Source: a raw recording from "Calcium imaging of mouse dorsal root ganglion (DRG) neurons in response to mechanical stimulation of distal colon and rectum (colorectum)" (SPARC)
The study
The authors record whole ganglia still connected to the distal colon and rectum (colorectum), ex vivo in warm Krebs solution, to find which sensory neurons respond to mechanical and chemical stimulation of the gut and in which ganglia they lie. Only a small share of a ganglion's neurons serve the colon.

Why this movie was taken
It is one of many recordings across ganglia, mice and stimuli. It shows the L5 DRG of mouse 20200329 (female, 18.5 weeks, zymosan group). The file name suggests graded colorectal distension, probably steps from 15 to 60 mmHg; onset times are not recorded. VGLUT2 sensory neurons express GCaMP6f, brighter when calcium rises. Widefield; 175 frames over about 35 s, one kept in 12, so brief events can be missed; scale unknown. Top: fluorescence as deposited, reduced in size. Bottom: same field, aligned, each spot's rise over its baseline relative to its surroundings (black none, white 4%), lightly smoothed. It hides field-wide changes; movement, focus shifts or debris can light it up, and rings or crescents are probably dust. Nobody chose this recording for its content; it may be uneventful.

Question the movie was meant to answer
Do any neurons in this ganglion change their calcium signal during the recording, and if so where and when?

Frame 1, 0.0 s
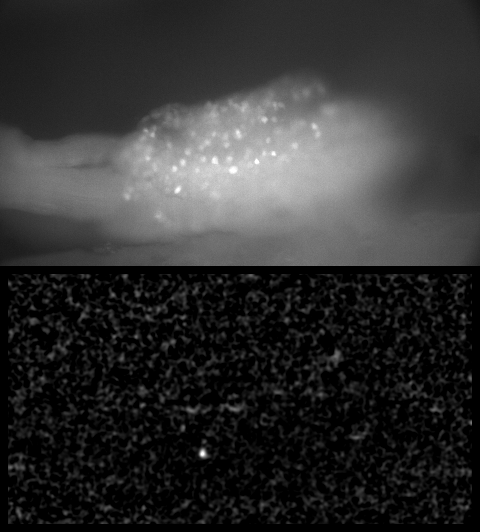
The L5 ganglion houses the cell bodies of sensory neurons whose single axon splits, one branch running to peripheral tissue and the other to the spinal cord. Its VGLUT2 neurons are glutamatergic, and many are nociceptors or mechanoreceptors. Colorectal distension would stretch endings in the gut wall, open mechanically gated channels and fire action potentials; when these reach the soma, calcium enters through voltage-gated channels and GCaMP6f brightens. Most L5 neurons serve the skin, muscle and joints of the hindlimb, so few, if any, should respond to the colon. Zymosan, an inflammatory yeast-wall agent, can sensitise colonic afferents in other studies.

At the start, dozens of somata stand out on one face of the ganglion, beside the nerve or root entering it. Their steady brightness reflects indicator level, resting calcium and depth, so the brightest cells are not necessarily active. Almost all sit at baseline, but one compact, soma-sized spot in the lower part of the ganglion is already raised, where the raw image shows no prominent cell. It is probably a dim or deeper neuron, either firing spontaneously or recovering from earlier activity; without the stimulus time, a distension response cannot be excluded. The faint crescents nearby are more likely dust than neurons.

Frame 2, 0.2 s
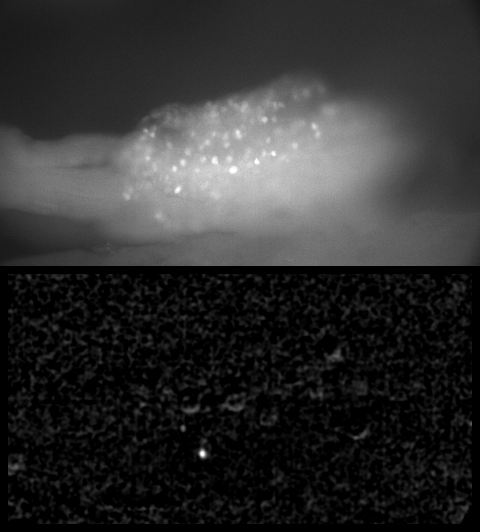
The one active candidate, the dim neuron low in the ganglion, still holds its calcium above baseline, with no clear rise or fall over 0.2 s. A single brief event would probably have started to fade, although GCaMP6f and calcium clearance in large DRG somata can take from a few tenths of a second to seconds. The steady signal therefore fits either continued firing or slow recovery, and this interval is too short to separate them.

A second, much weaker soma-sized spot a short way off was also faintly present at the start. It coincides with a neuron visible in the raw image, so it may be a slightly raised cell, but its signal is close to the noise. The other neurons remain quiet, with no coordinated recruitment of the kind a strong distension might cause. The crescents also persist in place and still look more like dust than neurons.

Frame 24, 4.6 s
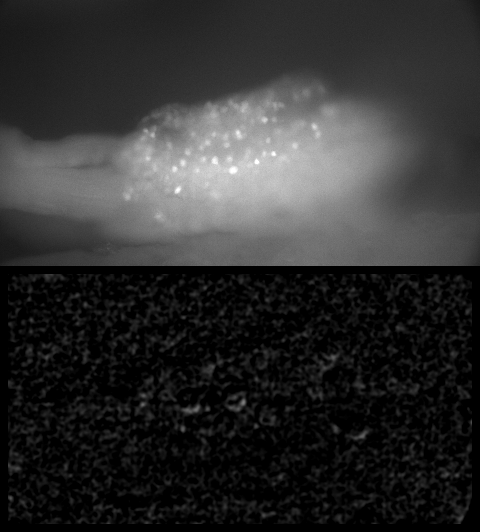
The neuron low in the ganglion has stopped the firing that raised its calcium and is returning to rest. Its GCaMP6f fluorescence holds nearly steady, about 5% above baseline, until 1 s, is down by about half near 2.5 s and is close to noise by 4.6 s. A plateau followed by a smooth decline suggests action potentials kept adding calcium until about 1 s and then stopped. Pumps in the plasma membrane and ER set much of the decay in other DRG neurons, with mitochondria contributing to large loads (PMC6709205). Bleaching or a focus shift should have affected neighbouring cells too.

The burst began before the recording, so its cause remains unknown. The weaker second spot persists without the same decay, which makes it less convincing as a calcium transient. A second neuron may be loading calcium: a compact signal at the edge of a bright soma in the middle of the cluster appears at about 3.2 s and climbs to roughly 2.4% by 4.6 s. It lies beside a hollow crescent, so a slight shift of that soma could contribute.

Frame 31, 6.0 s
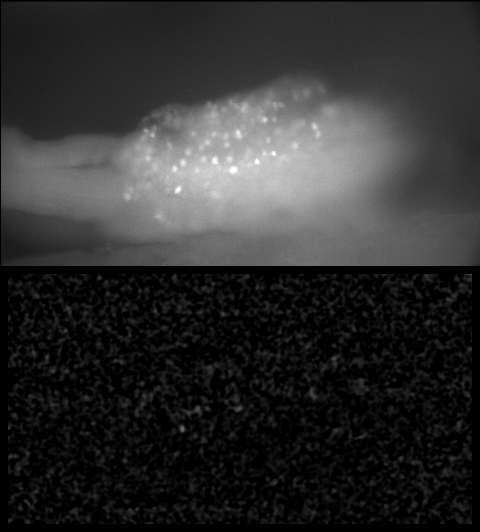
The whole ganglion is moved at 5.6 s, by roughly a third of a soma's width within about 0.4 s, and it stays displaced. The nerve still ties it to the gut, so filling the colorectum could tug it; the same ganglion jumps in this way in its other distension recording but not during mucosal shear. This is therefore probably the start of a pressure step, although pressure itself is not shown.

The low neuron's calcium finishes clearing and it does not fire again as the ganglion moves, which supports the end of one burst. The mid-cluster neuron's weaker signal, highest at 4.6 s, fades by 5.8 s; it rose before the jump, so the step did not trigger it.

The small spot over another mid-ganglion soma, clearest at about 5 to 5.8 s, has no sharp onset and could come from a slight shift of that bright cell. The crescents fade together as the ganglion moves and fill no soma, which fits dust. No group of neurons is recruited.

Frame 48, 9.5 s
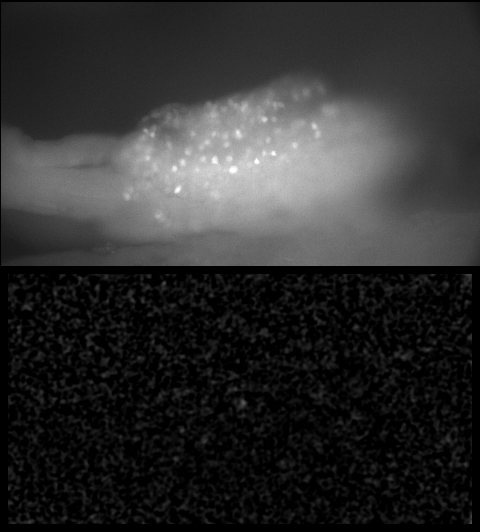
Nearly all of the ganglion stays at rest although it is held in its displaced position throughout, so a low pressure step, if that is what moved it, recruits no group of neurons. The one candidate is the mid-cluster neuron that was also raised at 4.6 s. Its compact signal is low at 6.6 s, present from 7.0 to 7.8 s, slightly weaker at 8.2 s, highest at about 8.6 to 8.9 s, roughly 2.4% above baseline, and fading by 9.5 s. Waxing and waning suits a few separate action potentials or short bursts, each adding calcium that is partly cleared before the next.

The signal keeps almost the same place on the tissue before and after the ganglion moved, which favours a cell over dust. But it sits at the edge of a bright soma, where a very small shift could also show. Having risen once before the displacement, it is not clearly driven by it.

The other mid-ganglion soma fades toward noise without a transient. The low neuron shows no second burst.

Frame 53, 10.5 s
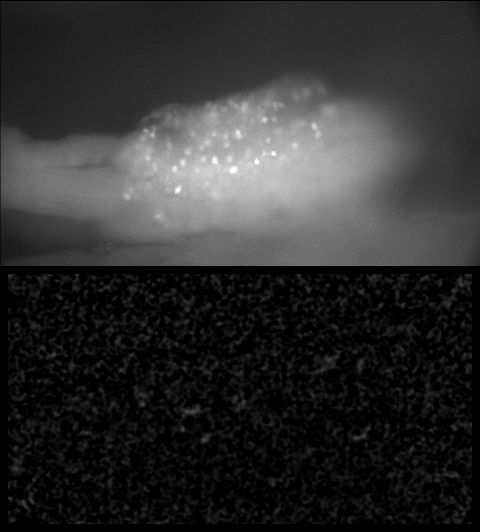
The ganglion slides back toward its starting position at 10.5 s, about 5 s after it was displaced. In earlier work with such a preparation each colorectal pressure was held for 5 s (PMC6513768), so this is probably the end of one distension step, the gut relaxing its pull through the nerve. The faint elongated patches that appear together at 10.5 s, at least one over tissue with no distinct somata, fit that movement rather than recruitment of colonic afferents.

No neuron shows convincing firing as the ganglion moves. The mid-cluster candidate sinks from 9.5 s to about half its peak by 10.1 to 10.3 s, with no further peak, as clearance of a small calcium load would allow.

A second weak spot, lower in the exposed cluster and close to the low neuron, is a little clearer from about 10.1 to 10.5 s. A few action potentials in a dim cell could do this, but its signal has been faintly present for seconds and has no sharp onset. The low neuron remains quiet.

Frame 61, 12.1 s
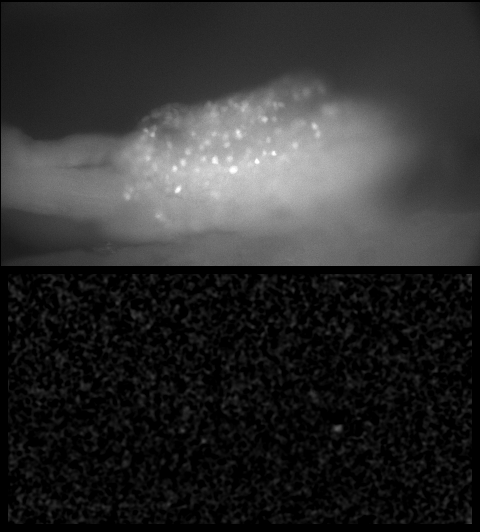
A neuron in the diffusely glowing part of the ganglion may be starting to load calcium, but the ganglion is also beginning to move again. A compact signal is doubtful at 11.3 to 11.5 s, faint at 11.9 s and clear by 12.1 s, over tissue where no soma is in focus. That suits a deep or dim cell whose light is scattered by overlying tissue, with a few action potentials opening voltage-gated calcium channels. It is still below 4%, and needs to persist or decay smoothly to be convincing.

At 12.1 s a second displacement starts, about 1.6 s after the first ended. The spot strengthens and the elongated patches vanish at that moment, so movement could account for both. If the pull comes from the gut, this is probably the next pressure step, and a rise at its onset would be what a colonic afferent does; one weak spot cannot decide between them.

The weak spot low in the exposed cluster shows no transient.

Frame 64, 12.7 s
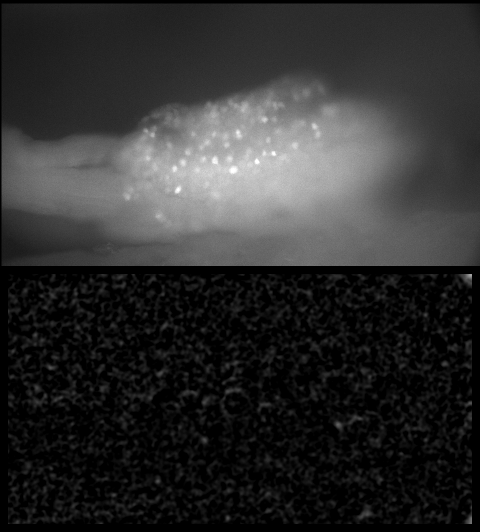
The ganglion completes its second displacement by 12.3 s, to about half a soma's width or more from where it began and farther than the first time, as a stronger pull from the gut would do. It then stays put. The arcs and ring that return in the middle of the ganglion keep hollow outlines, which fits tissue carried past fixed dust, not recruitment of neurons.

In the diffusely glowing tissue a compact signal dims slightly at 12.3 s and is brighter again by 12.7 s. The brighter spot lies about half a soma's width from the one seen at 12.1 s, so the two need not be the same cell. Because the later rise continues after the ganglion has stopped moving, a few action potentials in a deep neuron become a better explanation for it. An arc from the returning dust lies almost against it, so part of the signal may not come from a soma. No other soma fills.

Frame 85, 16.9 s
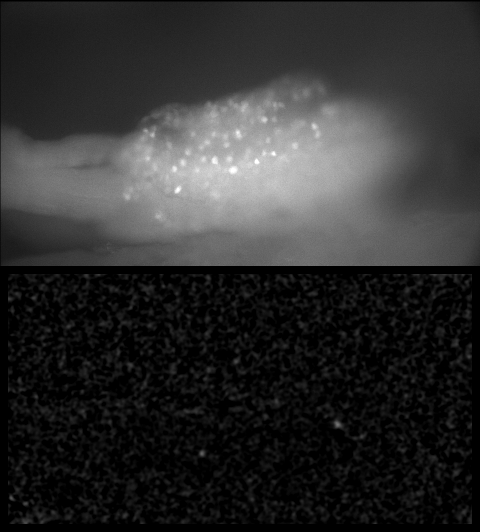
The neuron low in the ganglion fires again. Its calcium, at rest since about 6 s, starts to rise at about 13.7 s, hovers near 0.6%, then climbs to about 1.8% between 16.1 and 16.5 s and is just past its peak at 16.9 s. The signal fills the same soma that was bright at the start, at roughly a third of that level, so fewer action potentials probably opened its voltage-gated calcium channels this time. The ganglion stands still in its displaced position while it rises, so movement does not explain it.

The deep neuron in the diffusely glowing tissue probably fires intermittently. Its signal peaks at 13.3 s, is lost by 14.3 s and returns in nearly the same place from 16.5 s. A signal at this site also waxes and wanes in this ganglion's separate shear recording, where no such displacement occurs, which favours a cell over dust.

The low neuron's main rise comes about 4 s into the presumed pressure step and peaks before the ganglion moves back at 16.9 s. That could be a late response or spontaneous firing. No group of neurons is recruited.

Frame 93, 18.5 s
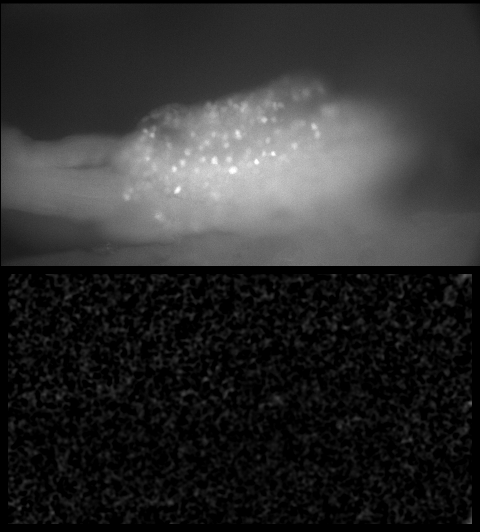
The low neuron's second calcium load clears: its signal falls from 1.5% at 16.9 s to 0.6% at 17.7 s and a trace by 18.5 s. The quicker return than after the first burst fits a smaller load, handled by the same pumps.

The deep neuron in the diffusely glowing tissue stays raised to about 17.3 s, drops sharply by 17.7 s and leaves only a faint signal. It rose before the ganglion slid back at 16.9 s and outlasted that movement, which favours firing.

A third neuron, in the middle of the exposed cluster, may add a little calcium at about 17.9 to 18.3 s. It reaches only about 1%, and a dust arc lies against it, but a signal at this site rises more strongly in this ganglion's shear recording without displacement.

The flat streaks across the mid-ganglion go as a third displacement begins at about 18.5 s, some 6.4 s after the second. That regular spacing suits pressure steps rather than random drift. No group of neurons joins in as either movement occurs.

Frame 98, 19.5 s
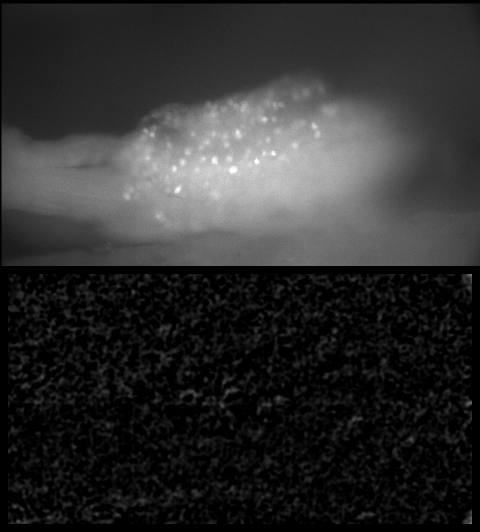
The ganglion's neurons stay near rest in the first second of the third displacement, so the step that moved the ganglion recruits no group of afferents at its onset. The low neuron's calcium finishes clearing without another burst, and the deep neuron in the diffusely glowing tissue shows only a faint signal. The mid-cluster neuron may be loading a little calcium by 19.5 s, but the nearest arc is close to it.

The ring and arcs that return in the mid-ganglion from 18.7 s, clearest at about 19.1 s, are the same hollow outlines seen during the second displacement. Calcium filling a neuron should light the whole soma, so these are dust crossed by moving tissue. The elongated patch in the diffusely glowing tissue strengthens with them and peaks on an arc beside the deep neuron, so it says nothing about that cell.

Quiet somata do not prove silent axons, because a few action potentials may admit too little calcium to detect through scattering tissue.

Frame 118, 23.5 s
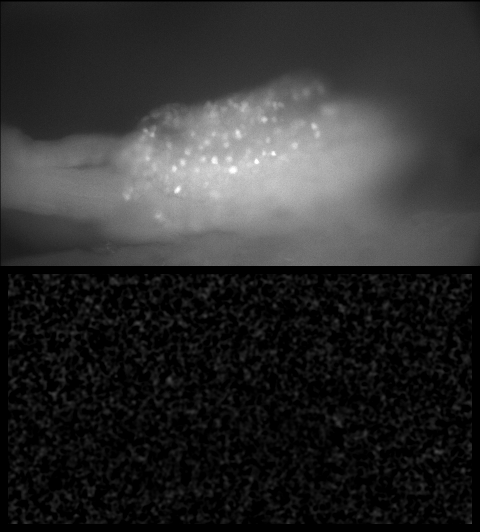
The ganglion is held in its third displaced position until about 23.3 s and slides back at 23.5 s, once more after about 5 s, yet no group of neurons is recruited. The mid-ganglion arcs keep their hollow outlines while it is held and go when it returns, as dust should. The low neuron does not fire a third time.

The deep neuron in the diffusely glowing tissue probably fires weakly, with a small compact signal at about 20.3 to 20.9 s and a clearer one at 23.1 to 23.3 s, both while the ganglion stands still. The mid-cluster neuron has a weak rise at about 19.7 to 20.1 s, gone by 20.7 s. Brief, separate events like these fit a few action potentials rather than steady drive.

In other studies, many colorectal mechanoreceptors keep firing, though adapting, while distension is held, so a responding soma should stay raised for seconds. None does here. Scarcity would explain that: of 791 colorectal afferents recorded in mouse L5 to S1 ganglia, only 7 lay in L5 (PMC6513768).

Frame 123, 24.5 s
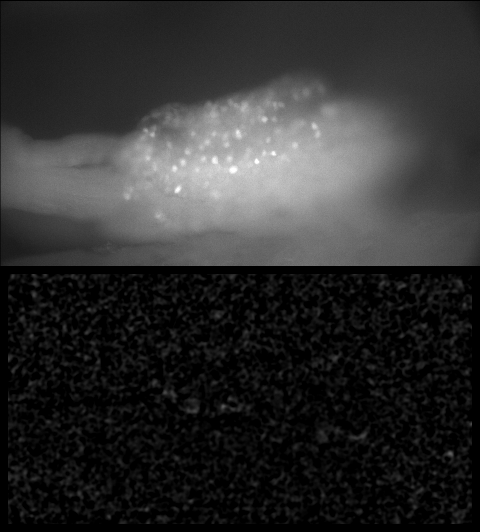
A neuron in the middle of the exposed cluster probably fires a few action potentials. Its compact, filled signal appears by 23.7 to 23.9 s, peaks at about 24.1 to 24.3 s, some 1.5% above baseline, and is weaker by 24.5 s. It lies at the tip of a returning arc, so dust may add to it, but a signal at this site also rises in this ganglion's shear recording without displacement. Here the ganglion is between displacements, so the firing does not need a pull from the gut.

The other returning outlines are probably movement rather than calcium entry. Mid-ganglion arcs absent at 23.5 s are back by 23.7 to 24.3 s in the form they take whenever the ganglion lies near its starting position. One has rounded into a soma-sized patch by 24.5 s, but it grew from a ring and is not convincing. The spot beyond the ganglion, where no somata are visible, is probably debris.

The deep neuron's region is only faintly raised, the low neuron is quiet, and no group of neurons is recruited.

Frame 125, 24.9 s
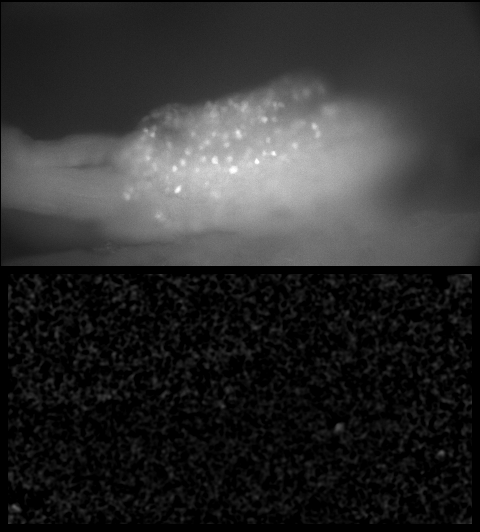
The ganglion begins a fourth displacement at 24.9 s, 6.4 s after the third, and a compact, soma-sized signal in the diffusely glowing tissue appears as it does. The spot is doubtful at 24.5 s, faint at 24.7 s and clearer by 24.9 s. A few action potentials in a deep cell could produce this. But it lies about half a soma's width from the deep neuron's usual position, close to where a similar spot showed at the onset of the second displacement. That repeat makes movement at least as likely as firing, unless the cell answers the onset of each pull; no clear spot appeared here when the third began.

The mid-cluster neuron's small calcium load is clearing, and the rounded patch beside it vanishes with the mid-ganglion arcs, so that patch was probably movement. The spot beyond the ganglion changes position relative to the tissue, as debris would but a soma would not. The low neuron stays silent, and no group of neurons is recruited.

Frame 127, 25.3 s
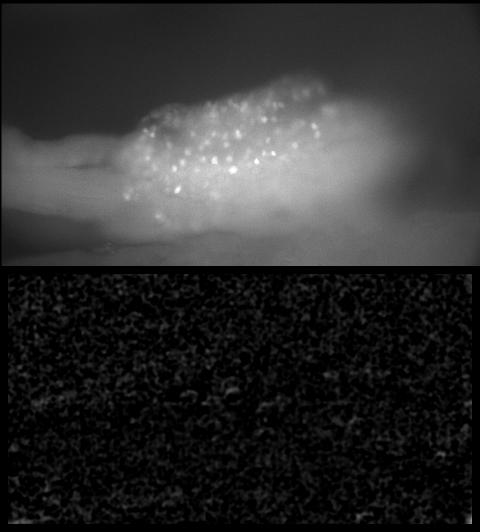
The possible deep neuron in the diffusely glowing tissue does not sustain its signal as the ganglion completes its fourth displacement. The compact spot, clear at 24.9 s, is weaker at 25.1 s with a faint streak beside it, and by 25.3 s only thin, faint streaks remain there. A few action potentials could leave a calcium load small enough to be cleared this fast, within GCaMP6f's range, but the rise and fall together span less than a second and stay well below 4%.

The timing favours movement. The spot shows only while the ganglion is in passage between its two positions, and fades as the mid-ganglion arcs take up the form they had in earlier displacements, faint at 25.1 s and clearer at 25.3 s.

The low neuron stays silent and no soma fills with calcium. If these displacements mark pressure steps, the onset of the fourth, probably the strongest, recruits no group of L5 neurons.

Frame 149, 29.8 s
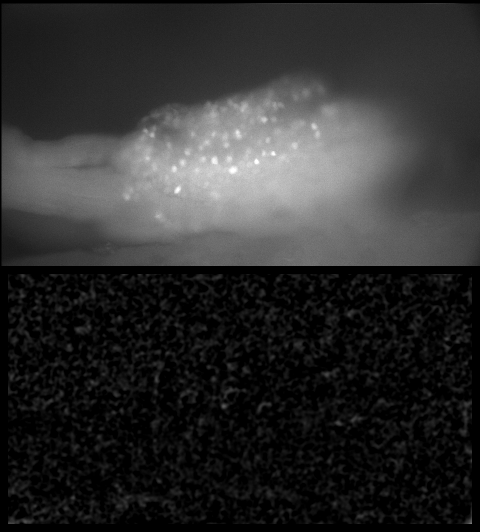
A neuron in the middle of the exposed cluster fires a burst during the fourth displacement. It is the cell that brightened briefly at about 24.2 s. Its filled signal starts to climb at about 26.5 s, is clear by 27.1 s, is strongest, about 2% above baseline, at 28.0 to 28.4 s, and is down to about 1.4% by 29.6 s. Action potentials opening voltage-gated calcium channels over a second or two would give this gradual rise, with pumps clearing the load more slowly after firing slackens.

The ganglion is held still throughout, so a shift does not explain it, and the arc touching the spot was already there at 25.3 s. A signal at this site rises in the same way in this ganglion's shear recording.

If the displacement marks the strongest pressure step, the timing would suit a high-threshold colonic afferent answering after a delay of 1.5 to 2 s. But the cell also brightened at 24.2 s between displacements, which fits spontaneous firing better. The deep neuron's region shows only faint streaks until a weak signal at about 29 s, the low neuron stays silent, and no group of neurons joins in.

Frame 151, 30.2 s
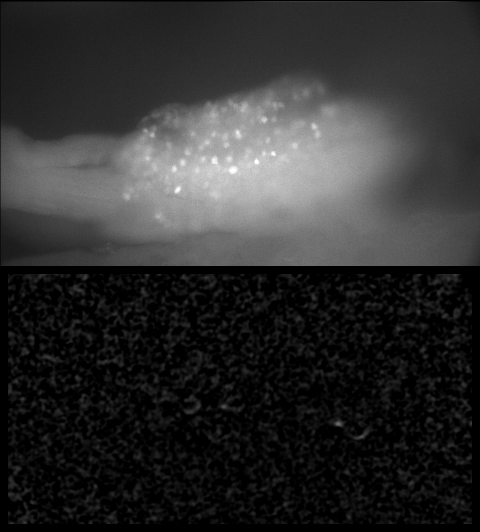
The ganglion slides back at 30.0 s, ending its fourth displacement after about 5 s, and two neurons keep their own time across the movement. The mid-cluster neuron goes on clearing its calcium: its signal, about 1.4% at 29.6 s, is near 1.2% at 30.2 s in the same place, while the hollow ring and the streak that now touches it are the outlines that appear whenever the ganglion returns.

The deep neuron in the diffusely glowing tissue brightens, faint at 29.8 s, clearer at 30.0 s and still rising at 30.2 s. A few action potentials in a deep cell could do this, and a signal at this site fluctuates in the shear recording without displacement. Its start coincides with the ganglion's return, however, so either the end of the pull or movement itself could contribute.

The low neuron stays silent. No group of neurons is recruited as the ganglion returns, so there is no sign of an off-response in L5.

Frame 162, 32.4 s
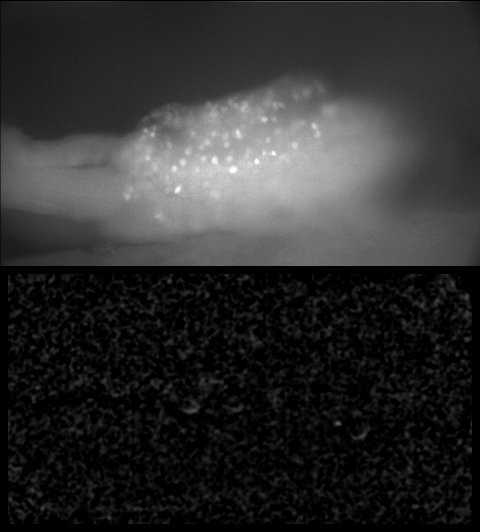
The deep neuron in the diffusely glowing tissue behaves like a firing cell while the ganglion lies almost still. Its compact signal peaks at about 30.5 s, falls to half by 31.2 s, rises again at about 31.6 s and is still raised at 32.4 s. A few action potentials with partial clearance between them would do this. The arc beside it stays nearly steady, and the ganglion hardly moves after 30.2 s, so tissue sliding past dust is a poor explanation. The signal stays well below 4%.

In the mid-ganglion, a ring at 30.2 s becomes a patch at 30.6 s, a ring again at 31.6 s and a patch at 32.0 s. Calcium in a soma would change brightness, not switch between hollow and filled, so this is probably very slight movement or focus change over dust.

The mid-cluster neuron's calcium returns to baseline by about 32 s, the low neuron stays silent, and no fifth displacement follows. Firing by the deep cell with no pull on the ganglion looks spontaneous. No group of neurons is recruited.

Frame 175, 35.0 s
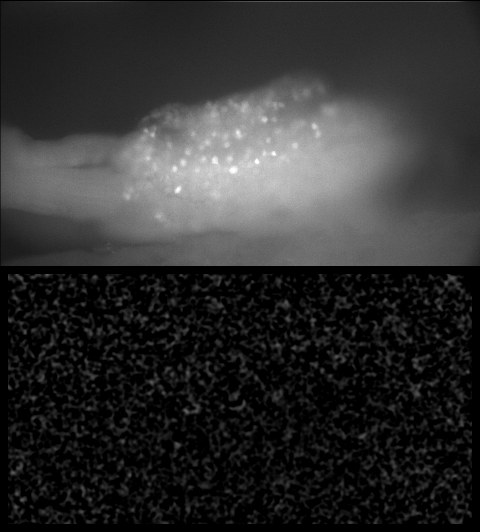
The deep neuron in the diffusely glowing tissue fires weakly once more before the recording ends with the ganglion at rest. Its compact signal is lost by about 32.8 to 33.0 s, back by 33.4 s, highest at about 34.2 s and gone by 34.8 s. The ganglion does not move measurably in this time and the neighbouring arc changes little, so repeated brief bursts explain the flicker better than tissue movement. Noise is higher at 35.0 s, so a very weak signal could be missed there.

Over the whole movie the low neuron gives the clearest calcium signal: raised at the start, back to rest by about 5 s, and firing again, more weakly, at about 14 to 18 s. The deep neuron and one mid-cluster neuron add smaller, repeated rises. The ganglion was displaced four times for about 5 s each, which probably marks the distension steps, yet none of these cells follows the four steps. No group of neurons is recruited, so this recording shows no recognisable distension response in L5, though weak or deep responders cannot be excluded.

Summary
The L5 ganglion contains the somata of sensory neurons, most of which serve the hindlimb and few the colon. Distending the gut should open mechanically gated channels in colonic endings. Action potentials that reach the soma then let calcium in through voltage-gated channels, and GCaMP6f brightens.

Here one dim neuron low in the ganglion was already calcium-loaded at 0.0 s, about 5% above baseline. Its signal held to about 1 s, halved by about 2.5 s and was near noise by 4.6 s, as expected when pumps and organelles clear calcium after a burst. It fired again more weakly, rising from 13.7 s, peaking at 16.5 s near 1.8% and clearing by about 18.5 s.

A deep neuron in the diffusely glowing tissue rose about 1 to 2% several times, most clearly at 13.3, 16.5 to 17.3, 23.3, 30.5 and 34.2 s. A mid-cluster neuron rose at about 24.2 s and from 26.5 to 31 s, highest at 28.4 s. A second mid-cluster spot, at 4.6 and 7 to 9.5 s, is less certain because it borders a bright soma.

The ganglion itself was displaced four times, from about 5.6 to 10.5, 12.1 to 16.9, 18.5 to 23.5 and 24.9 to 30.0 s. The arcs and rings change with these moves and are dust, not neurons.

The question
Yes, a few neurons changed their calcium signal: the low neuron twice, the deep neuron repeatedly and the mid-cluster neuron late. The low neuron's first onset and true peak precede the recording.

When the stimulus acted can probably be inferred. Four displacements of about 5 s match the 15, 30, 45 and 60 mmHg steps of 5 s used in earlier work (PMC6513768). They recur in this ganglion's other distension recording and are absent from its two shear recordings. Pressure itself was not shown.

No neuron followed the four steps. The low neuron's second rise came in the second step but not the third or fourth, and the site gives a large signal in one shear recording. The deep and mid-cluster neurons also rose between or after steps, and their sites are active in the other shear recording. Spontaneous firing is therefore likelier than a graded distension response, but a response to single steps cannot be excluded. No group was recruited, which fits L5 holding only 7 of 791 colorectal afferents recorded elsewhere (PMC6513768). Weak, deep, very brief or field-wide responses could have been missed.

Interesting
1. The active neurons have no prominent soma in the raw image, or only a faint one, while the brightest somata show no convincing transient. They may lie deep, or have little indicator or low resting calcium. I am fairly sure of the mismatch but not its cause. Confocal or two-photon imaging, then a depolarising high-potassium pulse, would show their depth and whether the bright cells can respond.

2. The activity looks spontaneous, since it continues outside the displacements and at the same sites under a different stimulus. Confidence is moderate. Spontaneous calcium transients are known in DRG neurons of mice with inflamed tissue (PMC11017743), so zymosan could contribute, but this movie has no control animal. Recording without stimuli before and after blocking the pelvic nerve with lidocaine, in saline and zymosan mice, would separate peripheral from ganglionic origin.

3. The ganglion moves with the presumed pressure steps, least in the first. The distending gut probably pulls on it through the attached nerve; confidence is fairly high for the timing and moderate for the cause. Simultaneous pressure recording would test it, as would slackening or pinning the nerve. A pull could also excite axons directly, so any response locked to a step should be checked with the nerve held still.

